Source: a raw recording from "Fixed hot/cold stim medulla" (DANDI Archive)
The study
The authors image live zebrafish larvae while the water flowing past is warmed and cooled, to ask how medulla neurons represent hot and cold.

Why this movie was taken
It is one of many planes recorded one after another, each during its own run of the same roughly 18 min sequence; it was not chosen for what it shows. Fish 62, 5 days old, nac -/-; Elavl3-H2B:GCaMP6s, plane index 8, aimed at the medulla; neighbouring regions may be included. GCaMP6s sits in neuronal nuclei: each small spot is a nucleus, brighter when its neuron is active. One grey panel, 0-1068 s, 171 frames, each a 6.3 s average, so fast events are blurred; 0.893 µm pixels, fixed contrast, no motion or bleaching correction; focus may drift and speckle is noise. Orientation may be rotated or mirrored. Approximate temperature: 24.7 °C to 38 s; 20.6 by 85; 24 at 112-144; 28 at 172-203; 31 at 224-315; 20.7 by 427; 19.3 by 505; 23.6 by 550; 25.2 by 635; 30 at 671-745; 26 by 818; 24.2 by 883; 20.5 by 930; 19.3 by 977; 26 at 1015-1031; 25.4 by 1058; 26.8 at end.

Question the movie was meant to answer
Does the brightness of any nuclei change with water temperature or its rate of change, and if so, where and when?

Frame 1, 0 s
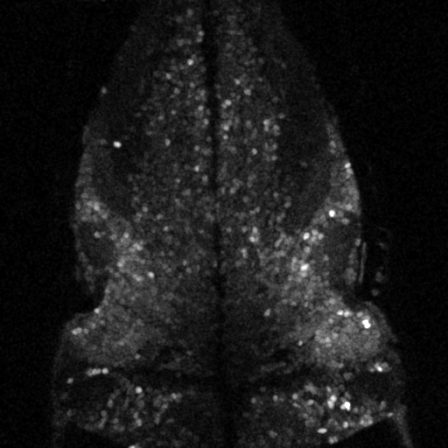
This is the living hindbrain of a 5-day-old zebrafish larva. Medullary neurons flank the dark midline, probably narrowing toward the spinal cord at the tapered end. Their nuclei form longitudinal bands beside darker lateral territories, probably neuropil, where axons and dendrites meet and a nuclear reporter finds few targets. At the broad end, the densely packed lateral nuclei are probably cerebellar granule cells, with midbrain beyond the dark gap.

From other work in larval zebrafish, trigeminal and other somatosensory neurons carry skin temperature into the hindbrain, where some neurons follow warmth or cold and others its rate of change; these circuits help set swimming and turning. The coming warm and cool swings test which neurons here do this. A firing neuron admits calcium, which brightens nuclear GCaMP6s and fades over seconds, so responses will look smoothed and somewhat delayed.

At the starting 24.7 °C, most medullary nuclei are dim, with scattered brighter ones on both sides, one isolated in the lateral neuropil, and more in the lateral hindbrain and midbrain. That fits sparse ongoing activity, but uneven expression would look the same; one frame cannot separate them. It is a reference, not yet evidence of temperature tuning.

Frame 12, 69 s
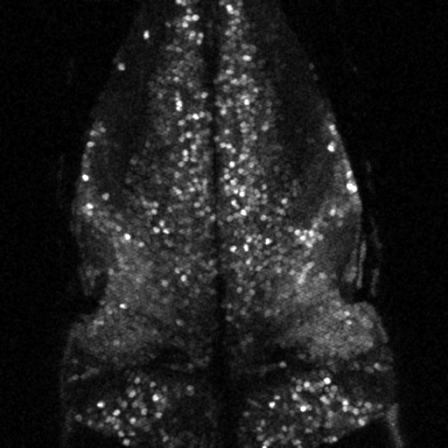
Many medullary neurons appear to have fired together late in the cooling ramp. From 13 to 57 s their nuclei stay mostly dim and the pattern steady, even after cooling begins at about 38 s. By 69 s, at roughly 22 °C, bright nuclei crowd both bands beside the midline, with more along the lateral hindbrain edge. The cerebellar granule-cell territory does not brighten, so this is not a general gain in signal.

Midbrain neurons behave differently. They start to brighten around 44 s, soon after the water begins to cool, and climb gradually in both lobes before jumping with the medulla at 69 s. A gradual build-up is what a cold-driven population would show, though one ramp cannot separate cold from cooling rate.

The delay and abruptness argue against medullary neurons simply tracking temperature. Cold input may have crossed a threshold, or the fish may have struggled, recruiting motor and arousal circuits. Some brightening could also come from a focus shift: an isolated nucleus in the lateral neuropil disappears and others appear, although several landmarks persist. Whether it recurs with later cooling will help decide.

The 0 s frame was a poor reference, because different nuclei were in view by 13 s, probably as the focus settled; 13–57 s is the better baseline.

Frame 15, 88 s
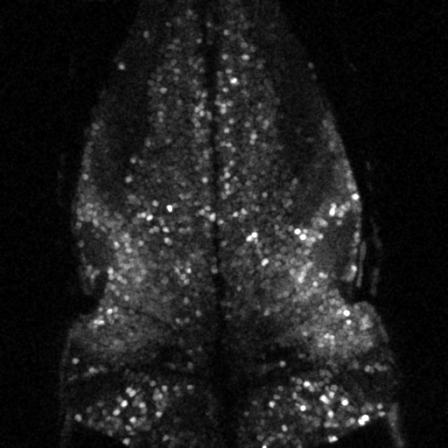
The medullary neurons do not hold a cold response, but the rostrolateral hindbrain and midbrain do. Nuclei in the midline bands stay bright, and some grow brighter, to 75 s, but by 82 s most are dim, while the water is still near its coldest, about 20.6 °C. That was a burst that ended before the cold did, as in a struggle or a response to the cooling rate, rather than a readout of absolute temperature.

Over the same seconds, neurons along both oblique neuropil margins brighten by about a fifth over their pre-cooling level, cerebellar nuclei brighten more modestly, and the midbrain stays well above its own, to 88 s. These are candidates for cold-driven activity.

A change of focal plane also contributes. Nuclear GCaMP6s usually fades over seconds, yet within one frame a different set of nuclei appears beside the midline, bright cells along the lateral edge fade, and a ring-like outline emerges in the midbrain. The view at 82–88 s resembles the pre-burst view more than the burst does, so the tissue probably shifted during the burst and then settled back. Compared between those two like views, many midbrain and margin nuclei are brighter in place, favouring calcium.

The cerebellum's steadiness at 69 s therefore did not exclude a shift in plane.

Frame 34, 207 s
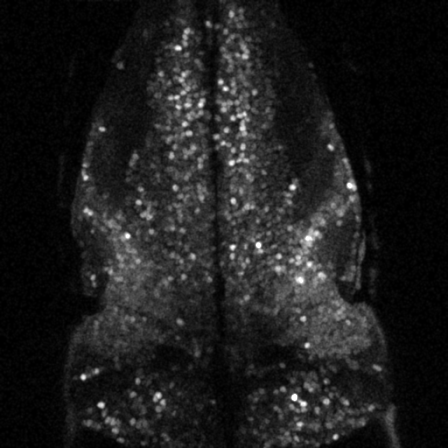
The caudal medulla fires a moderate bout as the water rewarms and a stronger one in the warmth. Its bands rebrighten at 94–100 s, flicker to about 113 s, and are dim by 119 s with the water near 24 °C. They stay mostly dim as the water rises toward 28 °C, begin to brighten by 182–188 s, and by 207 s fill both sides of the midline with bright nuclei.

Other groups follow the temperature more closely. Midbrain neurons that were bright in the cold fade to their starting level by about 107–119 s, during rewarming. From 157 to 182 s, as the water warms to 28 °C, neurons of an oblique cluster at one neuropil margin brighten, with a few opposite, then dim as the bands recover. From about 176 s two nuclei in the cerebellar territory of one side start to brighten, while the rest of that territory dims slightly.

The tissue moves between 170 and 188 s, so the switch from oblique clusters to bands may partly reflect focus. From 188 to 207 s, however, a nucleus at the neuropil margin and others along the lateral edge keep their places, making calcium entry the likelier cause of the later brightening.

Because the band activity comes both in rewarming and late on the 28 °C plateau, it does not follow temperature or its rate simply. A struggle or swimming drive is possible, especially since a similar bilateral brightening occurred during cooling.

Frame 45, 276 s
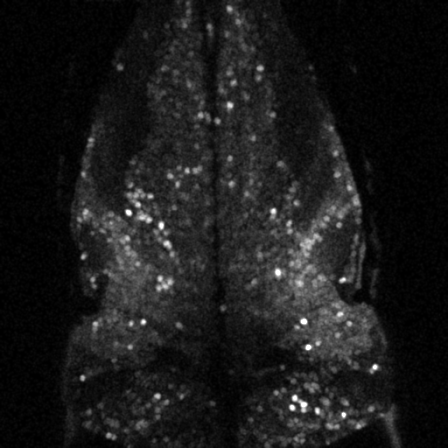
The caudal medulla does not hold its activity as the water warms. Its nuclei are already dim by 220 s, while temperature is still climbing toward 31 °C. They brighten again around 232–251 s on the plateau, most strongly at 245 s, then fade to sparse bright cells by 276 s with the heat unchanged. This argues against slowly integrated heat input. Streaked tissue and different nuclei at 232–239 s, then distorted texture at 251 s, show the tissue moving during this episode. Struggling, with motor circuits firing while the plane shifts, is the likelier explanation, though the frames do not show behaviour.

More rostrally, neurons in paired oblique clusters at the neuropil margin behave differently. They are bright on both sides from 214 s, when the last warming ramp is under way, dim when the caudal bands peak at 245–251 s, and return at 257–270 s. By 276 s one side remains strong while the other has thinned to a few nuclei. They are candidates for heat-driven or turning-related neurons, but the dip shows that motor activity or a depth shift also changes them.

The steadiest heat candidates are two nuclei in the cerebellar territory of one side. Having brightened through the 28 °C step, they reach a high level by 220 s and mostly hold it through the caudal bout and its movement, which a brief change of plane would not easily allow.

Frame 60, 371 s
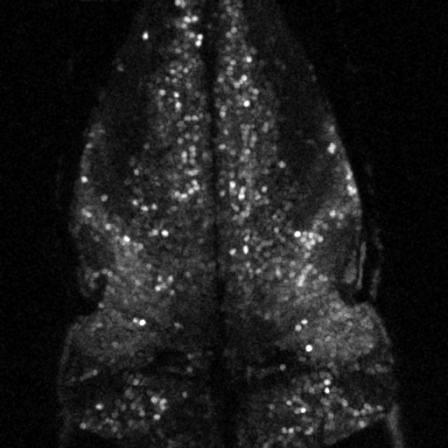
The caudal medulla is firing in repeated, bilateral bouts that do not need cooling. Its midline bands brighten at 289–295 s, with the water still at 31 °C, are dim by 301 s, brighten moderately at 339 s and dim again at 352 s. From 358 s they brighten once more, including the spinalward end, and stay bright to 371 s. At 371 s the water is only about 26 °C, so absolute cold cannot be the trigger. Cooling may prolong the activity, but recurring swimming or struggling explains the bouts better.

A new depth probably enters by 339 s, yet several nuclei at the neuropil margin hold their places from there to 371 s, so the last rise is probably largely calcium, despite some smearing.

The oblique clusters stay active to 314 s, apart from a dip during the 289–295 s bout, then drop sharply at 320 s, within about 6 s of the start of cooling, with many of the same nuclei still faintly in place. That supports heat-driven activity, perhaps switched off by cooling itself, since the water is still near 30 °C.

The two nuclei in the cerebellar territory stay bright to 371 s, well after the other heat-active neurons have dimmed and through a marked change of view. They may be heat-driven with a slow decay or a lower threshold. The rest of that territory stays comparatively steady.

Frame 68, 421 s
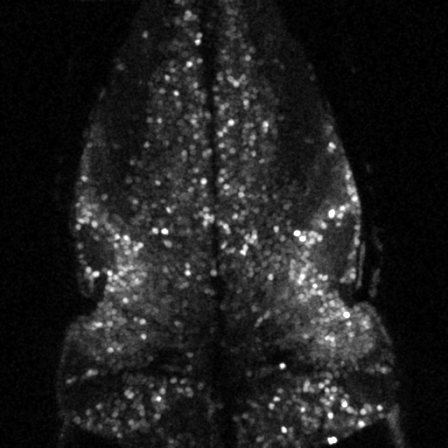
Activity now builds in the rostrolateral hindbrain and midbrain as the water cools from about 26 to 21 °C. From about 377–383 s, and more clearly from 396–402 s, neurons along the oblique neuropil margins and in the cerebellar territory brighten on both sides, by roughly a quarter to a half by 421 s. Midbrain neurons rise with them, and small groups near the midline of the rostral medulla emerge by 402–415 s.

The caudal bands do not shut down meanwhile: they waver between frames, with peaks near 389–396 and 408 s, and many nuclei stay moderately bright at 421 s.

The slow, bilateral build-up differs from the caudal bouts and is a better candidate for cold-driven activity, perhaps sensory input reaching hindbrain, cerebellar and midbrain circuits. It recalls the rostrolateral and midbrain activity of the first cooling. Granule-cell firing is likely but unproven. Several bright nuclei at the neuropil margin and beside the midline keep their places, favouring calcium, but others appear or vanish, so slow focal drift contributes.

The two cerebellar nuclei that were bright in the heat fade in turn between about 371 and 402 s, at roughly 26 to 23 °C. They lose signal while their neighbours gain it, so the territory contains opposite changes. The margin neurons lie lateral to the oblique clusters, which stay comparatively weak, so this does not count against the clusters' heat response.

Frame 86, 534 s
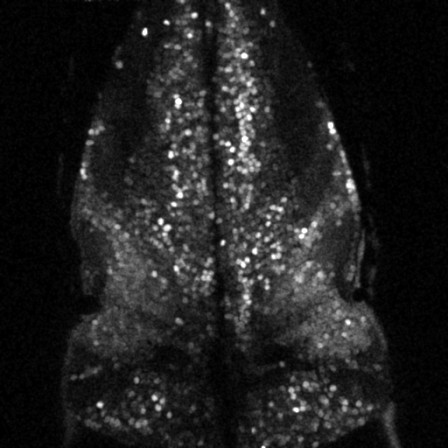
The cold-active neurons largely keep firing until the water rewarms, and then the medullary columns fire a new bout. Margin neurons are brightest to 459 s and partly decline afterwards, as does the midbrain, although the water stays near its coldest, 19.3–20.7 °C; adaptation and a depth change between 459 and 477 s could both contribute. Yet cerebellar neurons on one side are strongest at 490–496 s, and midbrain nuclei stay well above their warm level to about 509 s. All these groups fall together from 515 to 534 s, as warming begins. Sustained firing that ends with the cold fits a response to cold level, with some adaptation, better than one to cooling rate.

The caudal bands are also raised through the cold plateau, with short peaks at 452, 465 and 509 s, before dimming by 521–528 s.

By 534 s, at roughly 22 °C and warming, nuclei brighten abruptly in longitudinal columns on both sides, more strongly on one, extending into the rostral hindbrain. Several nuclei beside the midline and along the lateral edge hold their places from 477 s, so much of this is probably calcium. In other zebrafish work, hindbrain neurons of shared transmitter type form such stripes, and a medial one fires with swimming [PMC6134141]. Warming may recruit them, but bouts during cooling and steady heat favour motor drive; the asymmetry could reflect turning or a tilted plane.

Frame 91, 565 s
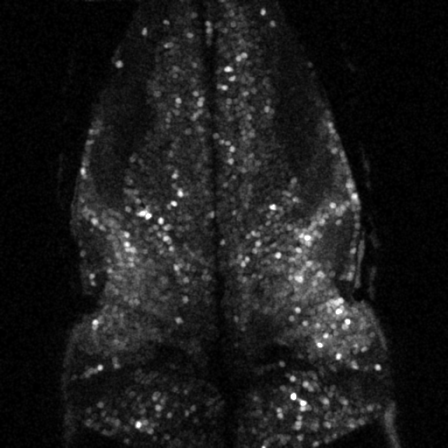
The medullary columns fire in two bouts within about 25 s, recruiting much the same neurons each time. After 534 s their nuclei fade through 540 s and are dim by 547 s, then rebrighten at 553 s, peak at 559 s and drop sharply by 565 s. The same column is stronger both times, and nuclei beside the midline keep their places, so this looks like one repeatedly engaged circuit. At 559 s an oblique row of neurons on that side joins more strongly.

The water only warms throughout, and the second peak comes after warming has slowed near 24 °C. Neither temperature nor its rate explains this on-off pattern; intermittent swimming or struggling drive fits better.

As the columns dim, at 547 and 565 s, scattered nuclei in the cerebellar territory brighten, mainly on one side. Granule cells may fire in alternation, but the plane may also be switching between two depths: the last drop is fast for nuclear GCaMP6s, and new nuclei appear at one oblique margin.

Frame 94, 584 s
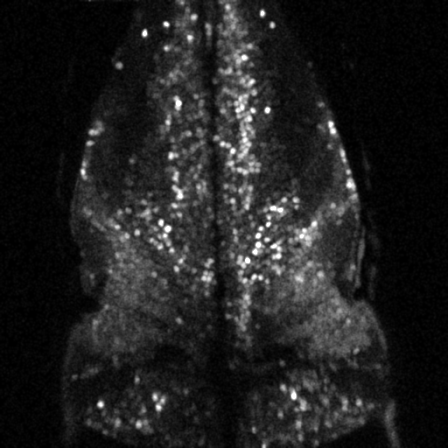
The hindbrain columns light up a third time after about 20 s of relative quiet, again more strongly on the same side. Their nuclei are dim at 572 s, only faintly outlined at 578 s as the tissue shifts, then bright from the spinalward end into the rostral hindbrain at 584 s. The oblique row on that side joins, with a weaker counterpart opposite. The water is near 24 °C and barely warming, so a temperature trigger is again unlikely; recurring, lateralised motor drive fits better.

A short chain of nuclei beside the midline and one at the neuropil edge occupy the same places at 565 and 584 s but are now brighter, favouring calcium entry. Focus also changes: cerebellar nuclei, most conspicuous at 572 s, vanish within one frame by 584 s, faster than nuclear GCaMP6s should fade, and midbrain nuclei are replaced. This weakens my suggestion that granule cells alternate with the columns; movement probably switches the depth, perhaps during the same motor bouts.

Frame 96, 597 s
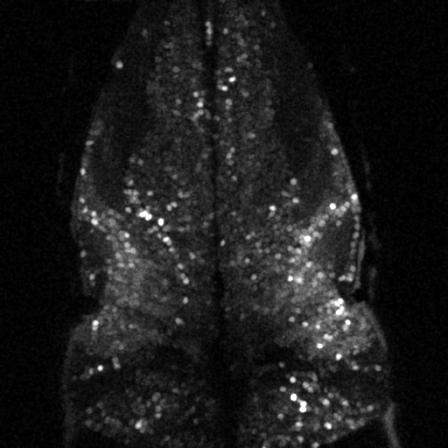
The third column bout has ended, and the nuclei in view are again those seen between bouts. At 591 s the columns and the oblique row have dimmed, but a short chain beside the midline and a nucleus at the neuropil edge keep their places, so part of this is probably calcium being cleared as firing stops. By 597 s those landmarks are gone. Small groups flanking the midline farther caudally, and the row along the opposite oblique margin that was bright at 565–578 s, stand out again, which points to a return to the earlier depth. The 591 s frame may average both depths, so the true decay rate is unclear.

Scattered nuclei in the presumed cerebellar territory reappear by 597 s, chiefly on the side where the columns were stronger. Their brightness probably reflects granule-cell activity, but its onset cannot be timed because these cells may simply have returned to view. The opposite oblique row is brighter than in the similar view before the heat, near 24 °C, so those neurons have probably become active since the rewarming from deep cold, and are not driven by heat alone. The water is still warming slowly, near 24.5 °C, so temperature does not explain the switch; the end of a motor bout, with the tissue settling back, fits better.

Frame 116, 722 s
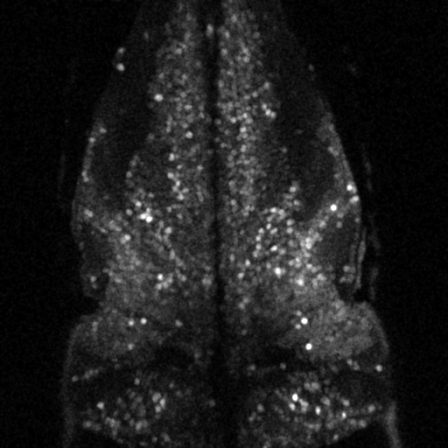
The medulla fires only weak bouts in slowly warming water, then stronger bilateral ones at about 30 °C. From 597 to 641 s its neurons mostly hold one pattern: dim midline bands, an active oblique row on one side and scattered active cerebellar nuclei. Brief, weaker column brightenings interrupt it at 622 s and, during the heating ramp, at 653 s, each time as the cerebellar nuclei recede. Tissue texture is distorted at 660 s. By 678 s both oblique clusters brighten, while the columns brighten diffusely through motion smear. The columns are dim at 704 s and strongly active at 722 s, more evenly on the two sides than in the 534–584 s bouts.

Constant heat cannot time this on-off pattern by itself. Heating may raise the vigour of motor bouts, probably swimming or struggling, but it does not start them, because weaker ones came before and during the ramp.

The oblique clusters are brightest on both sides near 697 s, when the columns are weak. One row was already active near 25 °C, so it is not purely heat-driven, but its opposite partner and extra nuclei at both margins are added in the heat. The two cerebellar nuclei that marked the first heating brighten again from about 666–685 s and are strong by about 700 s. Repeating on both heatings makes them the clearest single-nucleus heat candidates. The view also resembles that of the first heating, so a depth that follows temperature cannot be excluded.

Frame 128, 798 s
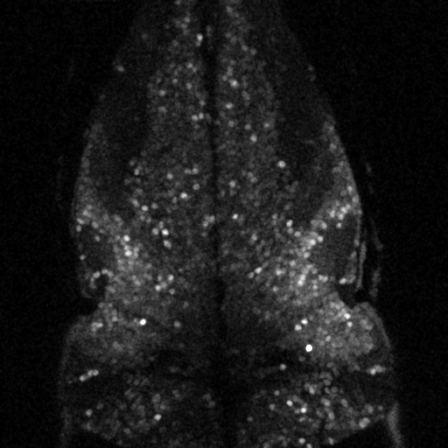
The hindbrain changes over at the start of cooling: heat-active oblique clusters switch off and caudal medullary neurons fire their longest episode. At 735–741 s, still near 30 °C, the midline columns dim while the paired oblique clusters stay active, so these clusters are not simply tied to the column bouts. The columns recover at 748 s and stay strong from about 754 to 779 s as the clusters fade. Many column nuclei keep their places to 773 s and fade through 791 s, consistent with calcium clearing.

The clusters' loss within about 10 s of cooling, as at 320 s, supports a heat response that cooling turns off. This time the columns fire at once, so motor state or depth could also suppress it.

At 791 s many more nuclei stand out at both oblique margins, but for a single frame and with the outline of the cell bands changed; by 798 s, near 27 °C, most have receded. That is too brief for a nuclear calcium response and is probably a passing shift of plane. The cerebellar territory brightens only slightly by 798 s, and the midbrain not at all, so cold-type recruitment has not begun.

The two cerebellar nuclei that brightened in the heat remain bright to 798 s, outlasting the clusters as they did in the first cooling. Slow decay or a threshold nearer 25 °C could explain this.

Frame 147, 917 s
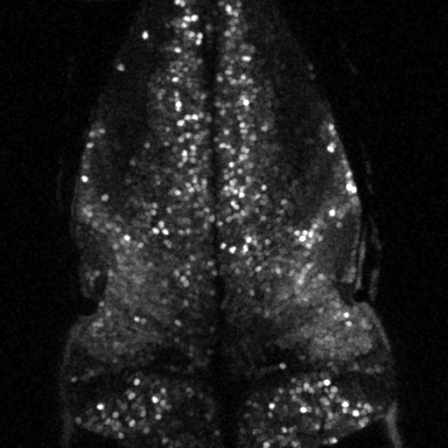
The caudal medulla fires a strong bilateral burst midway through the second fast cooling ramp, after midbrain neurons have begun to respond. During the slow cooling to 24 °C the hindbrain is largely quiet: apart from small rises at 810 and 829 s the bands stay dim, the oblique margins are no brighter than before, and cerebellar nuclei return only to about their starting level at the same temperature. The two heat-active cerebellar nuclei fade between about 804 and 860 s, near 26–25 °C.

From about 885–892 s, as fast cooling begins, midbrain neurons brighten steadily, with the margins following more weakly by 911 s. By 917 s, at about 21.5 °C, bright nuclei crowd both midline bands, the lateral edge and the midbrain, while cerebellar nuclei recede for that frame, probably through a shift of plane.

This closely repeats the 69 s burst in distribution, temperature and delay of about 31–34 s after ramp onset, so fast cooling deserves some weight as a trigger. Cold input may be driving these neurons, or provoking a motor bout; earlier bouts in steady or warming water show cooling is not required. A trio at one neuropil margin, the opposite oblique cluster and two cerebellar nuclei hold their places, favouring calcium, though other nuclei change.

The midbrain's gradual rise on both fast cooling ramps, and not during the slow one that stayed above 24 °C, supports a response that needs temperatures below about 24 °C or faster cooling.

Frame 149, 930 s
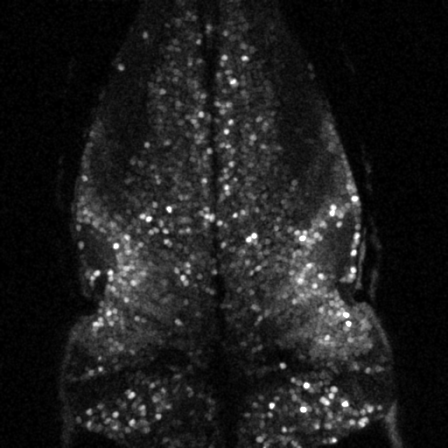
The caudal medullary burst ends while the water is still cooling, near 20.5 °C, and activity continues in the rostrolateral hindbrain and midbrain. Many midline-band nuclei keep their places but dim by 924 s, and a nucleus in the lateral neuropil fades stepwise in place to 930 s, consistent with calcium clearing as firing stops. The bands are then sparse, except for a few bright cells close to the midline.

Neurons at the oblique margins, along the lateral rim of the neuropil and in the cerebellar territory brighten on both sides from 924 s, and midbrain nuclei stay far above their warm level. Both fast cooling ramps thus give a caudal burst that ends before the cold does, with rostrolateral and midbrain activity that outlasts it. That separates two kinds of response: an episodic one, favouring cooling rate or a cold-provoked motor bout, and a sustained one, favouring cold itself.

Two cerebellar landmarks and the margin cluster persist, but new midline nuclei and a ring-like midbrain outline, as at 82 s, suggest the plane also shifts back. Because this view resembles that of the slow cooling before the ramp, when the same margin and midbrain nuclei were dim, their brightness now is probably calcium.

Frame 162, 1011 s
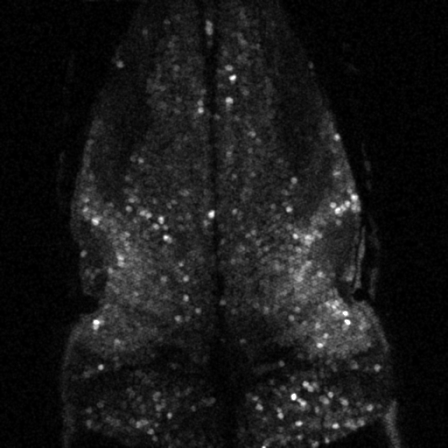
The hindbrain's cold activity switches off as the water rewarms fast, after the caudal medulla fires two more bilateral bouts in the cold. The midline bands brighten at 936–942 s, dim by 948–955 s and brighten again at 961–967 s, as the water cools only slowly toward 19.3 °C. A cluster at one oblique margin and a rostral medullary pair hold their places, so the on-off change is probably largely calcium. Cold-provoked motor bouts fit these better than cooling rate, and they resemble the bursts on the earlier cold plateau.

The sustained cold groups stay active through both bouts. Margin, lateral-rim, cerebellar and midbrain neurons remain bright to about 973 s, then decline from about 980 s as warming begins. By 1011 s, near 25 °C, the midbrain is back at its warm level and few margin nuclei remain bright. The same decline came with the previous rewarming at 515–534 s. Activity that appears below about 22 °C and ends on rewarming, whatever the columns are doing, fits a cold response well.

The bands rebrighten briefly at 992 s and are nearly silent by 1005–1011 s. A nucleus beside the midline and two in the cerebellar territory persist, while new nuclei at the oblique margin suggest some change of depth; this adds to the losses but does not easily explain why they match the end of the cold twice.

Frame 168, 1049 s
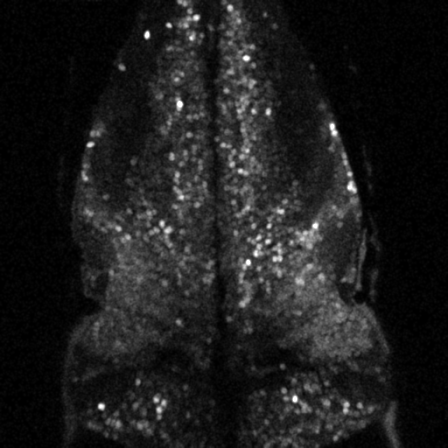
The caudal medulla fires another bilateral column bout after about 20 s of relative quiet. From 1030 to 1043 s its bands stay dim while the oblique row on one side, strengthened since 1011 s, remains active. By 1049 s nuclei brighten from the spinalward end into the rostral hindbrain, more strongly on the side opposite that row, where an oblique cluster joins. The water holds near 26 °C and then cools only slightly, so temperature is an unlikely trigger. Recurrent, lateralised swimming or struggling drive fits better, as at 534–584 s.

Depth changes too: scattered cerebellar nuclei vanish within one frame by 1049 s, although a nucleus at the outer edge and parts of the oblique row persist. At 1018 s, lateral medullary nuclei and an elongated body beside the midline appear, then largely disappear by 1024 s, too quickly for nuclear calcium clearance alone; movement probably contributes.

The oblique row's return in warmed water, as after the previous cold, suggests that rewarming from cold recruits it well below the hottest temperatures. The midbrain and margins stay at their warm, low level through the quiet period, so their fall by 1011 s was not just a pause between column bouts.

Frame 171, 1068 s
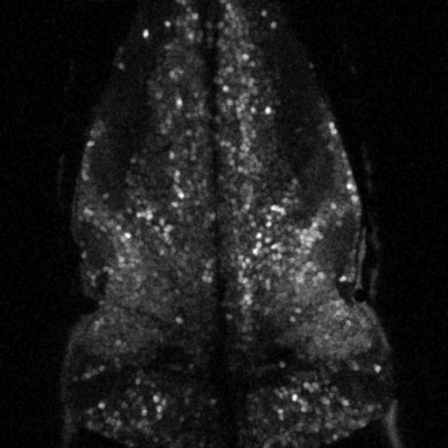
The hindbrain columns pause and then fire again within about 20 s, this time more weakly in the caudal bands and even more one-sidedly. Their nuclei dim by 1055 s, stay sparse at 1062 s, and rebrighten at 1068 s in the same column and oblique cluster as at 1049 s. The water passes through a small dip near 25.4 °C and is rewarming, too small a swing to account easily for this on-off pattern; recurrent lateralised motor drive still fits better.

Depth again switches with the bout: cerebellar nuclei stand out at 1055–1062 s and recede by 1068 s, while many nuclei from 1049 s reappear in place. Comparing those two similar views, the columns beside the midline are dimmer along their length but the oblique clusters are as bright or slightly brighter, so the clusters are not simply scaled copies of the columns.

Overall, the column bouts are not a thermometer, though strong cooling seems to promote them. The midbrain, margin and cerebellar neurons that were active in each cold period, and the two cerebellar nuclei active in each heating, are the better candidates for thermal responses. Without motion correction or behaviour, depth changes that follow temperature keep individual tuning provisional.

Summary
Temperature signals from the skin reach hindbrain circuits that help set swimming; here, calcium entering nuclei reports which neurons fire. The medullary columns beside the midline fired in bilateral bouts in every thermal condition: late in fast cooling (69–75 s, 917 s), on rewarming (94–100 s), in warmth and heat (207, 245, 295, 722 s), from the start of cooling (754–779 s), and near 22–26 °C (534, 559, 584, 1049, 1068 s). They were raised, with short peaks, from 358 s through the long cold plateau to 509 s, and again at 936–967 s. Recurrent swimming or struggling drive fits best, made likelier by cold, though behaviour was not recorded.

Other groups were steadier. Midbrain neurons, the lateral neuropil margins and, more weakly, the presumed cerebellum brightened in all three cold periods (about 69–100, 396–515 and 917–980 s) and faded on rewarming. Paired oblique clusters were active in heat (214–314, 678–741 s) and dropped within about 10 s of cooling. Two cerebellar nuclei were bright in both heatings and outlasted them (about 220–380, 700–810 s). Repeated depth shifts changed which nuclei were in view.

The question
Yes for groups of nuclei, with less certainty for single ones. About 66 of 385 nuclei examined became brighter as water cooled, with a strong inverse correlation to temperature (beyond −0.6), and 15 brighter as it warmed; only a few would be expected by chance. Of the nuclei picked as cold-active from the first two cold periods, over 90% brightened again in the third, by about twofold, in a view much like that before it. They lie mainly in the midbrain, the lateral hindbrain and close to the midline. Cold level explains them better than cooling rate, because most stayed active through the cold plateaus, with partial decline at the margins. The heat group is smaller: the oblique clusters, which also fire near 25 °C after cold, and the two cerebellar nuclei. The columns are not a thermometer: they fire at 584 s with little temperature change. Other recordings support the cold result: the lateral hindbrain and cerebellar territory were brighter in the cold in another plane of this fish, and lateral hindbrain nuclei in a second fish, but a third fish was mixed. The plane itself follows temperature in part, similar views recurring on both thermal cycles, so heat-active nuclei in particular may partly be nuclei brought into view.

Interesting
1. One column and its oblique row are repeatedly stronger on the same side near 22–26 °C (534, 559, 584, 1049, 1068 s), while the cold and post-heat bouts are nearly even (917, 760 s). This could be a turning-biased premotor circuit. The asymmetry is fairly certain, its meaning is not, since a tilted plane could contribute. Tail filming or motor-nerve recording, with volumetric imaging, would test it.

2. Fast cooling gives two responses: a caudal burst about 31–34 s after the ramp starts (69, 917 s), and a gradual midbrain rise that starts earlier and lasts until rewarming. A motor bout on top of sustained cold input could explain both. I am fairly sure of the timing, less of the cause. Paralysis would show whether the burst survives without movement, and randomised ramps would separate cold from cooling rate.

3. Two views of the tissue alternate with column bouts: scattered cerebellar nuclei vanish as columns brighten (584, 1049 s) and return between bouts (597, 1055–1062 s). Body movement or muscle tone may shift the brain; opposed granule-cell firing is less likely. I am fairly sure of the switching. A calcium-insensitive nuclear marker would separate depth from activity.

